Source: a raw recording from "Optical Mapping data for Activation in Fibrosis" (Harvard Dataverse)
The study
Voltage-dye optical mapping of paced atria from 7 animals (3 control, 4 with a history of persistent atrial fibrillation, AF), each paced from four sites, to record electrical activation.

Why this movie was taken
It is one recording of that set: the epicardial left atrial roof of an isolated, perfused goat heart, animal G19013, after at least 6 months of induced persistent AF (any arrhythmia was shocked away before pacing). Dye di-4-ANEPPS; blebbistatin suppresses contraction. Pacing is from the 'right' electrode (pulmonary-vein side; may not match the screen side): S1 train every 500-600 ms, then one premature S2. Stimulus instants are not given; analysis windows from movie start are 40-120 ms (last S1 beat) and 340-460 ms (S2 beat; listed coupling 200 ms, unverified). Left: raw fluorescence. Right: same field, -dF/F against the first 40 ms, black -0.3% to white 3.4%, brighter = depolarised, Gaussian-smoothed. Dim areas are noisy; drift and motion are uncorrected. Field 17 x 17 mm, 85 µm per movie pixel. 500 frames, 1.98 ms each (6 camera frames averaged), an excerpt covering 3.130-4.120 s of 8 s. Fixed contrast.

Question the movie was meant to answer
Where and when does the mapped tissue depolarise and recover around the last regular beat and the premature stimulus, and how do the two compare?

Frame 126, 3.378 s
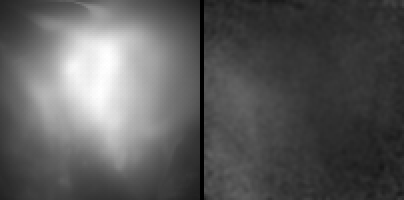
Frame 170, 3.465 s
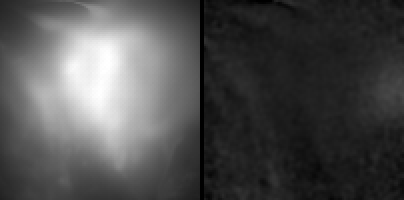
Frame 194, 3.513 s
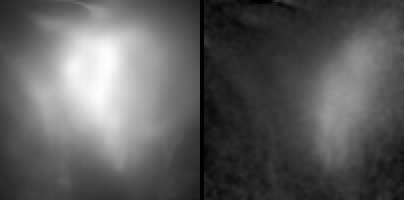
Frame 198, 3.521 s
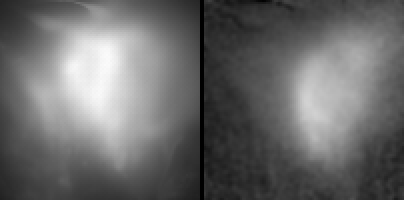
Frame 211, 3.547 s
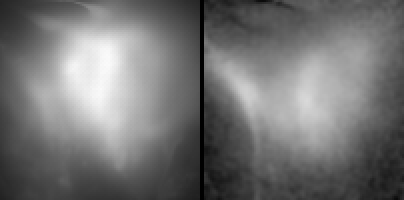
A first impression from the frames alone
The premature response waits about 90 ms as a weak patch, then the main wave starts several millimetres away from it. Seen: a weak patch appears at the margin at about 3.405 s, in the same place as the first S1 patch. It levels off and does not grow clearly through 3.469 s. The strong upstroke then starts as a focus about 4 mm inside the margin (3.497 s), which becomes an oblique strip (3.513 s). After S1 the wait was about 35 ms. A similar weak level is reached in both beats, which suggests a repeatable two-stage entry. Inference: a small captured or deeper source may supply too little current to excite the roof directly and excite it only after a long delay at a fixed exit site. Incompletely recovered sodium channels would lengthen the wait. The patch could instead be light scattered or current spread from tissue outside the field or below the surface. This matters because the apparent latency of the premature beat would then come mostly from the entry site, not from the mapped sheet.

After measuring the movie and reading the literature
Early-beat signal stalls beside the pacing wire
In one recording of one goat atrium with a history of fibrillation, the single regular and single early beat shown each began as a small weak spot at the edge where the paper placed a pacing wire, and the strong wave followed after about 34 ms in the regular beat but about 87 ms in the early one; why it waited is untested.

What cannot be tested comes first: the file has no stimulus times, depth recording, histology or second coupling interval. Everything below rests on one regular and one premature beat in one animal.

The weak, waiting patch is real. A spot at the middle of the right edge reaches half height at 59 ms in the regular beat and 275-277 ms in the premature beat. The paper placed pacing wires at the centre of each edge, so it lies where the 'right' wire should be, if image right matches that label. It is well above noise and absent later, when motion marks appear elsewhere; the tissue there does not measurably shift.

The main wave follows after about 34 ms in the regular beat and 87 ms in the premature one. Between the stages there is a foot, a plateau and a second upstroke. The premature edge signal falls from 0.85% to 0.58% before the main wave, partly because the background also falls. The patch edge creeps inward, nearly stops from 313 to 345 ms, then advances. Frame averaging and smoothing are too small to create this.

The first reader proposed a fixed exit. After the premature beat, tissue beside the patch leads the centre by 14-18 ms at all five thresholds. After the regular beat those regions agree within about 1.5 ms and their order depends on threshold. So the focal take-off is seen only in the premature beat. Where the regular beat enters is unresolved: it may come from depth, or spread quickly from beside the patch, which leads at some thresholds until its slow trend is removed. Scatter may exaggerate the synchrony.

I infer a small captured volume, poorly coupled to the sheet, escaping later when recovery is incomplete. The main rival is light or current from tissue just outside or below the field; the near-simultaneous half-rise across the patch favours some scatter. Patches are 218 ms apart against a listed 200 ms, so some delay may precede the patch.

The exact pattern appears in none of five other right-paced movies. One, G19004 (AF), shows a related hold-up, 46 ms in the regular and 87 ms in the premature beat between the same points. The absences elsewhere are visual; an automatic measure failed on the known case. No AF-versus-control claim is made.

The source paper does not describe this; its premature-beat window opens after the patch. Pacing-site latency is known, nearest in PMC5612260. What is left is an unusually visible example of a known kind.

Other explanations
1. Scatter or electrotonic spread from a source just off-field or below the surface, main wave arriving by another route (28% as sole account; probably contributes anyway). For: smooth fall from the edge and near-simultaneous half-rise. Against: profile broadens and its peak moves to x90-94 before take-off; S2 take-off is next to the patch. It still implies a real early source.
2. One continuous very slow wave (6%). For: the half-width creeps inward, so the refuting case is not wholly excluded. Against: almost stationary 313-345 ms, falling foot, separate second upstroke.
3. S2 main wave is a spontaneous beat unrelated to the patch (5%). For: suspected by the authors in another animal; one S2 only. Against: take-off beside the patch, quiet to 990 ms.
4. Motion, stimulus artefact, drift or display processing (1%). Against: no shift in the patch region, ~10-16 ms rise and >60 ms duration. Six-frame averaging (2 ms) and 1-pixel smoothing are far smaller than the 53 ms difference and ~4 mm distance. The -dF/F baseline does leave S2 riding on the S1 tail, which affects amplitude, not timing by tens of ms. Projection through depth by scatter can produce patch breadth and exaggerate S1 synchrony, but the same optics resolve S2 spread. The excerpt holds only one S1, so beat-to-beat repeatability is untestable.

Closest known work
NEAREST: PMC5612260 (opened by passages): human atrial extrastimulus study that separates pacing-site latency from intra-atrial delay; delay near the site correlated with S1S2delay (R2=0.83). Same kind of phenomenon; no optical image of a patch that waits.
PMC8496790 (opened; source): same hearts; premature beats enlarge slow-conduction areas in AF goats; no entry delay described.
PMC5874259 (opened by passages): review of source-sink mismatch and functional block after premature stimuli in ventricular infarct border zone; proposed mechanism, different chamber.
PMC6737394 (opened by passages): modelled and optically mapped delay of human atrial activation with acetylcholine and fibrosis; total time, not entry.
Search abstracts only: PMC7047215, PMC11584087 (layer dissociation and breakthrough models); PMC4400155, PMC6798176 (optical upstrokes mix depths); PMC13154084 (ventricular prepotential, long stimulus latency, remote breakout).
LEFT AS NEW: an optical picture of the two-stage entry in one AF-history goat, with the S2 wait 2.5 times the S1 wait.

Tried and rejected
Singular-value test for a fixed versus moving patch: the moving control also scored 99.4% in one component, so no power. Automatic early-to-median delay across movies: failed its known positive in G19013 (31 to 16 ms), not used to claim absence. Earliest single-pixel time picked noisy corners; replaced by region traces. My earlier claim that the two beats use different exits was narrowed: S1 order depends on threshold, differences <=1.5 ms between x76-84 and centre, and x86-94 leads by 2-6 ms at fractional thresholds.

